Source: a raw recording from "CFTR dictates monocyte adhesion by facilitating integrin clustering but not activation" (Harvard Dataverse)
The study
The authors examine how CFTR, the channel mutated in cystic fibrosis, relates to monocyte adhesion and to integrins. Flow-chamber recordings were made on three days, with or without the chemokine CCL2 and with 0, 10 or 50 µM CFTR inhibitor.

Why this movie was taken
It is one field of the CCL2, no-inhibitor condition, collected for comparison with the other conditions. 'Adherence' names the assay, not the behaviour of each cell. The sheets label the run '5P10I10CCL2'; the paper describes a P-selectin and ICAM-1 coating. Monocyte source, shear stress and time since perfusion began are unknown; no addition during filming is recorded. Single greyscale panel, transmitted light with DIC-like relief; no fluorescence, so integrins cannot be seen. Dark bands at top or bottom appear to be channel walls. Flow is taken as right to left (inferred). 512 x 512 px, about 0.97 µm per pixel (inferred); 30 raw frames, 0.1 s apart (inferred rate), 0 to 2.9 s, no printed clock, fixed contrast, no registration. The short excerpt limits what can be judged about lasting attachment, and cell density differs between fields.

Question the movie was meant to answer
Under flow with CCL2 and no inhibitor, which cells stay in place and which move, and how?

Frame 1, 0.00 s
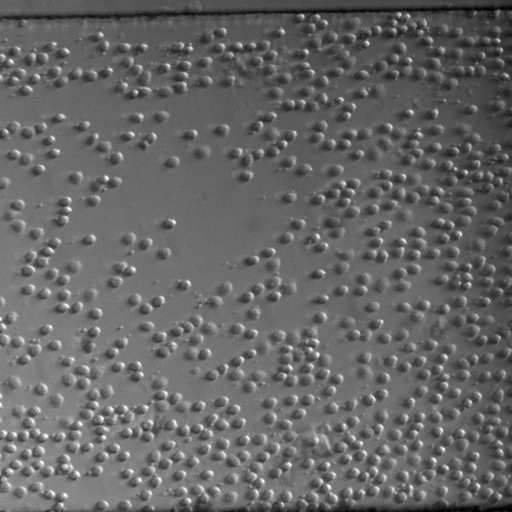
Monocytes leave the bloodstream by being caught and then held, and this chamber rebuilds that step with few parts: cells in flowing medium, P-selectin and ICAM-1 on the floor, and the chemokine CCL2. In work on vascular walls, P-selectin binds PSGL-1 through fast, short-lived bonds that let a cell tether and roll. CCL2 acting through CCR2 then switches β2 integrins such as LFA-1 and Mac-1 towards high affinity, and their grip on ICAM-1 resists the drag and arrests the cell. The CFTR channel is uninhibited here, so this field serves as a reference for how that balance of bonds and shear plays out.

At this instant hundreds of monocytes occupy the chamber, densest upstream and along the lower wall, with a sparsely populated patch in the middle. Nearly all are rounded, with no obvious spreading, so few have progressed to the flattened, crawling shape that can follow firm arrest. Many have crisp relief and probably lie near the floor, while blurred ones may sit higher in the stream; motion blur is less easily excluded. Some touch in short chains or clusters, perhaps by crowding or by cell-to-cell capture. A single frame cannot separate arrested, rolling and drifting cells; displacement over the next tenths of a second will.

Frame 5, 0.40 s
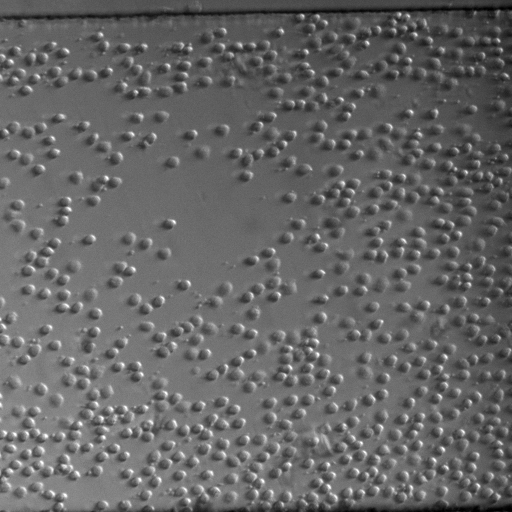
Adhesion is holding almost the whole population against the flow over this interval: nearly every monocyte, isolated or in a cluster, keeps its place for 0.4 s. Cells carried freely by the stream would probably have travelled several cell diameters. This fits integrins gripping ICAM-1, though P-selectin tethers could also hold a cell this briefly, and very slow rolling would be hard to detect.

A few exceptions stand out. Near the upper wall, a rounded monocyte slips downstream by 5-6 µm, about half a cell diameter, nearly all of it between 0.1 and 0.3 s at roughly 25 µm/s. It edges sideways as it goes and then stalls among its neighbours. Between that wall and the sparse patch, another creeps about 3 µm, roughly 7 µm/s. Both paces suit rolling on P-selectin bonds that keep breaking and re-forming, the first perhaps after several bonds let go close together, but rotation and bonds are not resolved.

The blurred cells also hold still, so they are unlikely to be drifting in the stream, and motion blur is now a poor explanation. They may sit above focus or be flatter. No cell visibly spreads, as expected in so short a time.

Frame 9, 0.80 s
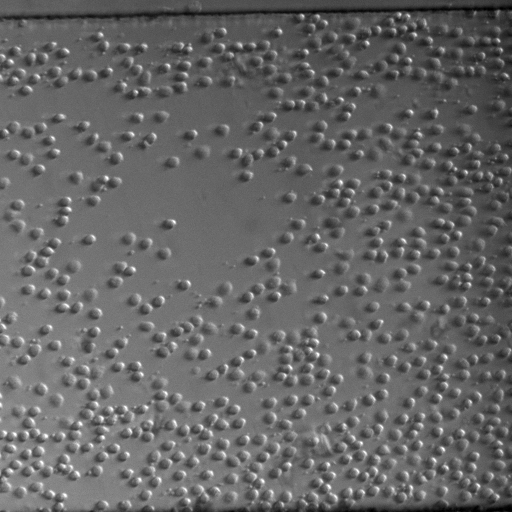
Firm holding persists: almost every monocyte keeps its place for another 0.4 s, so its adhesion has now withstood the drag for 0.8 s. That strengthens the case for integrin arrest but does not exclude long-lived P-selectin tethers.

The clearest exception is the monocyte between the sparse patch and the upper wall, which creeps on by another 3 µm at the same 7 µm/s or so. Such steady travel fits slow rolling, in which bonds lost at the rear are replaced ahead at about the same rate. The cell near the upper wall that slipped earlier has all but stopped; it may have been caught more firmly or lodged against a neighbour.

In the tight cluster just upstream of the sparse patch, one monocyte edges downstream by only 1-2 µm, about 3-4 µm/s, and its relief brightens while the cells touching it stay put. It is probably starting to pivot or roll on the floor or against its neighbours, as a few rear bonds let go; a slight tilt or change in height could also alter its relief.

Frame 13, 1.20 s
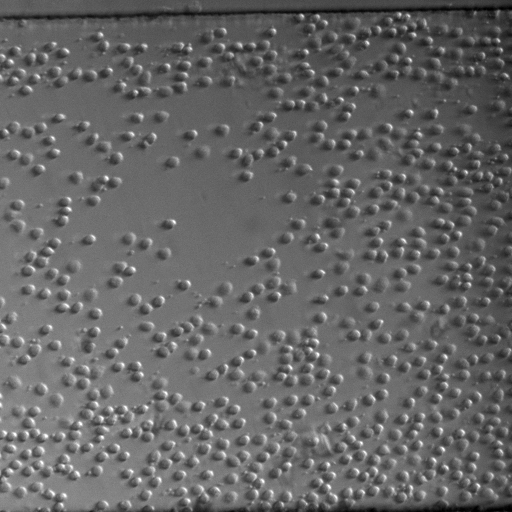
Adhesion still holds nearly the whole population, now for 1.2 s, while a few monocytes creep downstream one at a time. The cell in the cluster just upstream of the sparse patch advances another 3-4 µm, fastest in the last 0.1 s, and the bright relief it had gained fades again while its neighbours stay fixed. Continued travel with changing relief makes rolling over the floor or around a neighbour more likely than a brief tilt, although rotation is still not resolved.

Near the upper wall, another rounded monocyte shifts about 6 µm past stationary cells. Almost all of this comes in 0.2 s, at about 25 µm/s, and then it nearly stops. The cell between that wall and the sparse patch slows to about 5 µm/s. These uneven steps are far too slow for free drift and probably reflect P-selectin bonds breaking at the rear as new ones form ahead, or a partly engaged integrin grip that slips.

Against the lower wall, far upstream, a monocyte that has edged along slowly turns faint and blurred at 1.2 s, as though its last bonds are giving way. Held and creeping cells lie side by side, so the difference probably comes from each cell's own bonds, perhaps how far CCL2 has activated its integrins, as well as from local drag.

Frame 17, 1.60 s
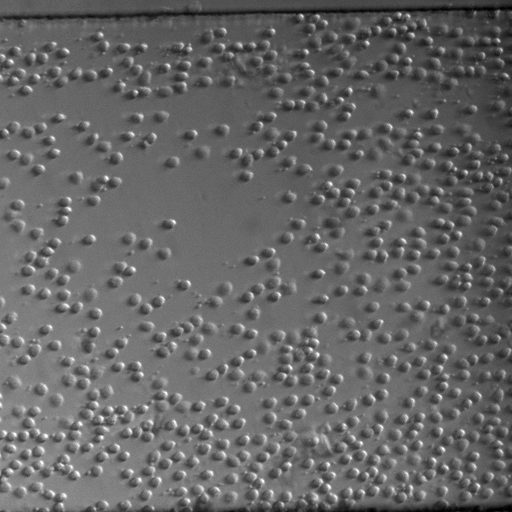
One monocyte loses its hold completely while nearly all the others stay attached, now for 1.6 s. The blurred cell at the upstream end of the lower wall is gone from its place by 1.3 s. A faint streak runs downstream from there along the wall at roughly 600 µm/s, about 50 cell diameters a second. It shortens at 1.5 s, and by 1.6 s a rounded cell overlies a held cluster about 175 µm away. Most simply this is one cell carried close to the floor by drag and then caught, probably by the clustered cells or by fresh P-selectin tethers. Its ride shows that the flow can sweep an unbound cell away, so the cells that stay put are being held.

The weakly held cells meanwhile move far more slowly. The monocyte in the cluster just upstream of the sparse patch covers about 6 µm, most of it in the first 0.2 s at roughly 20 µm/s, veers sideways past its fixed neighbours and almost stops. Its surface becomes crisp with a dark pit, as if another face were turning into view, which favours rolling. Between the patch and the upper wall, another slides about 6 µm, also fastest early on. Both fit a handful of bonds breaking and re-forming, or an integrin grip that slips.

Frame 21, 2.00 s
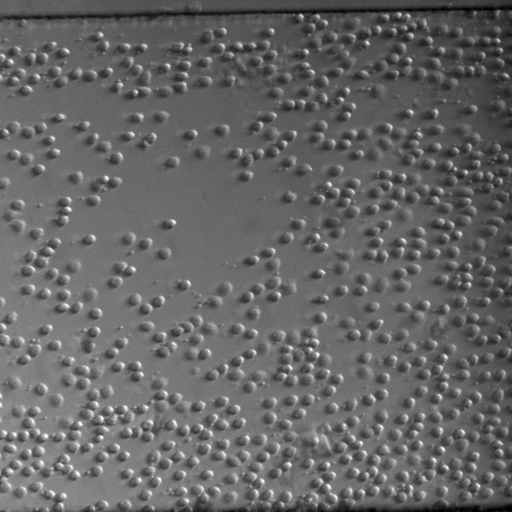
Adhesion continues to hold nearly the whole population, now for 2.0 s, and the balance between holding and slipping differs from cell to cell. The monocyte in the cluster just upstream of the sparse patch, which had been veering past its neighbours, now moves by no more than about 1 µm. It has probably been caught again by a new set of bonds or lodged against a neighbour. So brief a pause is too short to call integrin arrest.

The monocyte that streamed along the lower wall is still retained. It lies across a held neighbour, showing a ring-like outline there, and creeps only about 3 µm, so its capture has cut its speed roughly a hundredfold. Contact with the attached cell probably contributes to the hold, though tethers to the floor cannot be excluded.

Closer to the upper wall, the monocyte above the sparse patch creeps on by 2-3 µm, about 6 µm/s, without a full stop, as slow rolling on P-selectin would allow. Another, farther downstream on the same side of the patch, begins to edge along by about 2 µm. Cells start and slow at different times, so chance bond breakage in each cell probably matters more than any surge in flow, which would tend to move them together.

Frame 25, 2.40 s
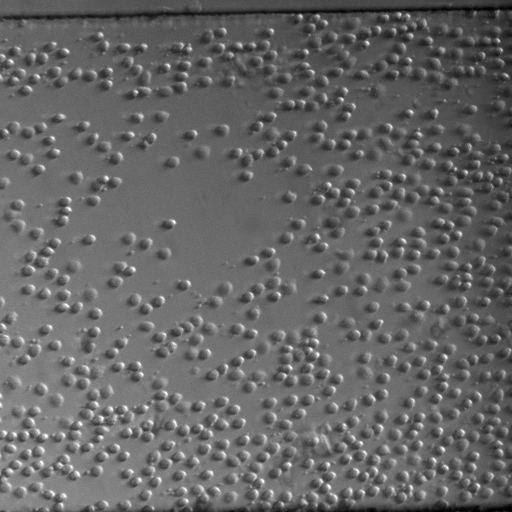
One monocyte loses its grip and hops downstream, while adhesion holds nearly all the others, now for 2.4 s. The cell sits downstream on the upper side of the sparse patch. It barely moves until 2.2 s, looks fainter and smeared at 2.3 s, and by 2.4 s a crisp rounded cell lies about 9-10 µm farther along, close against a neighbour. Most simply this is the same cell, though one cell leaving as another arrives cannot be ruled out.

At roughly 90 µm/s or more, the hop is about ten times faster than the usual creep, yet well below the 600 µm/s of the cell that streamed along the lower wall. That suggests the last load-bearing bonds failed almost together, and that new P-selectin tethers or its neighbour checked it within a fraction of a second; one sharp frame cannot show that it has stopped. Holding still for a few tenths of a second therefore need not mean firm integrin arrest.

The cell captured earlier at the lower wall also slips, sliding about 6 µm off the neighbour it had lain across, so that hold too was temporary. The neighbours of both cells stay put, which argues against a general flow surge.

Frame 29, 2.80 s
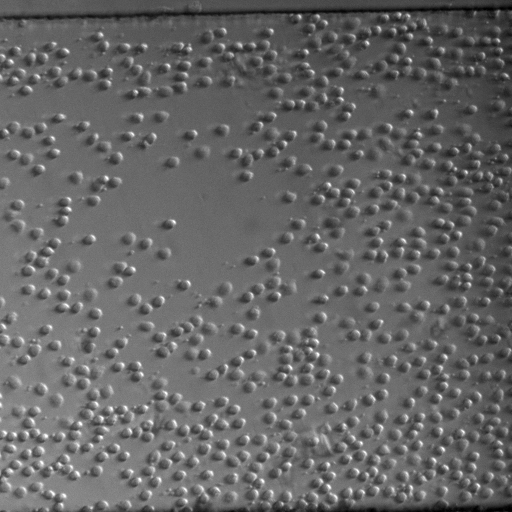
Adhesion holds nearly the whole population, now for 2.8 s, and the monocyte that hopped has been slowed rather than locked. It creeps about 1.5 µm, roughly 4 µm/s, beside the neighbour it met, so new tethers or that contact bear most of the drag, but it has not arrested.

At the lower wall, the cell that had slid off its neighbour skips a further 10-12 µm downstream by 2.5 s, about 100 µm/s, and then moves only slightly beside the next held cells. Release, a short run and another catch in quick succession fit a cell with too few bonds to settle, perhaps one whose integrins are barely engaged; crowding may be doing some of the catching.

Between the sparse patch and the upper wall, one rounded monocyte joins a small cluster as it creeps about 4 µm, roughly 10 µm/s, in small successive steps while most cells around it stay fixed. Gradual creep fits P-selectin bonds failing a few at a time, unlike the near-simultaneous loss suggested by the hops, although a slipping integrin grip remains possible. The cell that had veered in the cluster just upstream of the patch makes no clear advance.

Held cells stay rounded, so nothing here shows progression from attachment to spreading.

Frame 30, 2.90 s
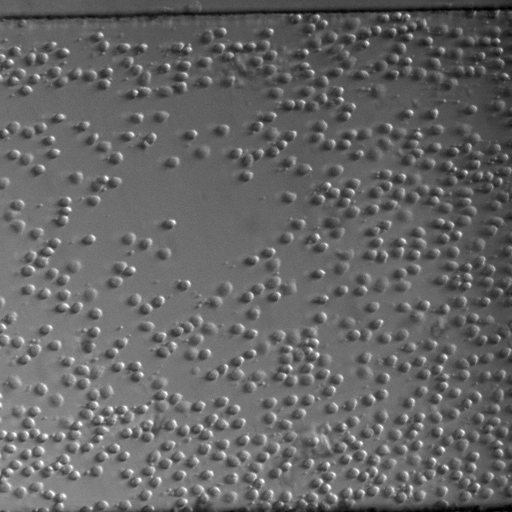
Adhesion keeps the population in place through the last 0.1 s, with no monocyte clearly changing position, either around the sparse patch or in the denser groups. Another hop at about 100 µm/s would have carried a cell roughly 10 µm, and none is evident. Creep at 10 µm/s would cover only about 1 µm, too little to judge here, so the slowly moving cells may still be slipping.

Over 2.9 s, then, most monocytes hold as rounded cells, roughly twenty shift by amounts from a micrometre or two to about two cell diameters, one probably hopped and was slowed again, and one broke free at the lower wall, streamed and was caught. This suits CCL2-activated integrins gripping ICAM-1 in most cells, with weaker or P-selectin-dominated bonding in the few that move, but neither bond is visible. The streaming cell, at roughly 600 µm/s, shows that drag is enough to carry an unbound cell away, at least beside that wall. Shear itself is unknown, so how much force the grip could resist remains unmeasured.

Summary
In vessels, P-selectin–PSGL-1 bonds tether and roll monocytes, and CCL2 through CCR2 can activate and cluster β2 integrins so that they grip ICAM-1 (PMC13685610). Here hundreds of rounded monocytes occupy the chamber from 0.00 s, and nearly all, about 96%, keep their places to 2.90 s. None visibly spreads.

Roughly twenty move, all downstream. Between the sparse patch and the upper wall, one advances about 22 µm, roughly two cell diameters, the best sign of rolling. Two near the upper wall cover about 10-11 µm in bursts and then stall. A cluster cell just upstream of the patch travels 12-14 µm, mostly between 0.80 and 1.60 s, veering past fixed neighbours. Others creep a few micrometres along the lower wall.

A cell farther downstream creeps about 4 µm by 2.00 s, probably hops 9-10 µm near 2.3 s, then creeps on. The most dramatic event is at the lower wall: one monocyte lets go at about 1.2 s, streams some 175 µm at roughly 600 µm/s, and by 1.6 s is caught on a held cluster, from which it slips again at 2.2-2.5 s.

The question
The movie answers partly. Nearly all cells stay, isolated or clustered. The movers lie mainly along the two channel walls and on the upper side of the sparse patch; most average 1-8 µm/s, with uneven steps, one probably hops at about 90 µm/s (2.30-2.40 s), and one streams freely (1.20-1.50 s).

How they move is less certain. Slow, intermittent travel and changing relief fit rolling, but rotation is unresolved and slipping integrins could look alike. The streaming cell shows that drag removes an unbound cell, so staying still means being held; whether integrins do the holding is not shown, and shear is unknown. In a companion field without CCL2, about three quarters of tracked cells crept more than 3 µm in the same time, at about 2-3 µm/s, against about 2% in this field and in a second CCL2 field. That fits CCL2 turning rolling into arrest, but so few fields of differing density cannot prove it, nor show what CFTR contributes.

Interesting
1. Several monocytes keep moving while neighbours hold, and movers gather near the channel walls, also in the second CCL2 field. This could reflect differences in PSGL-1, CCR2 or integrin activation and clustering, weaker coating at the edges, or altered flow there. I am fairly sure of the pattern, unsure of the cause. Coating maps, longer tracking and an active-integrin antibody would separate these.

2. Cells probably creep, hop and creep again. Few bonds may share the load until near-simultaneous failure releases the cell, and new bonds then slow it. I am moderately sure of the hop, since one cell replacing another remains possible. Faster imaging with stepped shear, and blockade of P-selectin or β2 integrins, would test it.

3. Some movers slow or stop beside held neighbours, most strikingly the streaming cell, which stops overlying one. Neighbours may shelter, obstruct or capture them. My confidence is moderate for that cell and low for the rest, because crowding makes contact likely by chance. Comparing capture and pause times at different densities, with and without PSGL-1 or L-selectin blockade, would help.

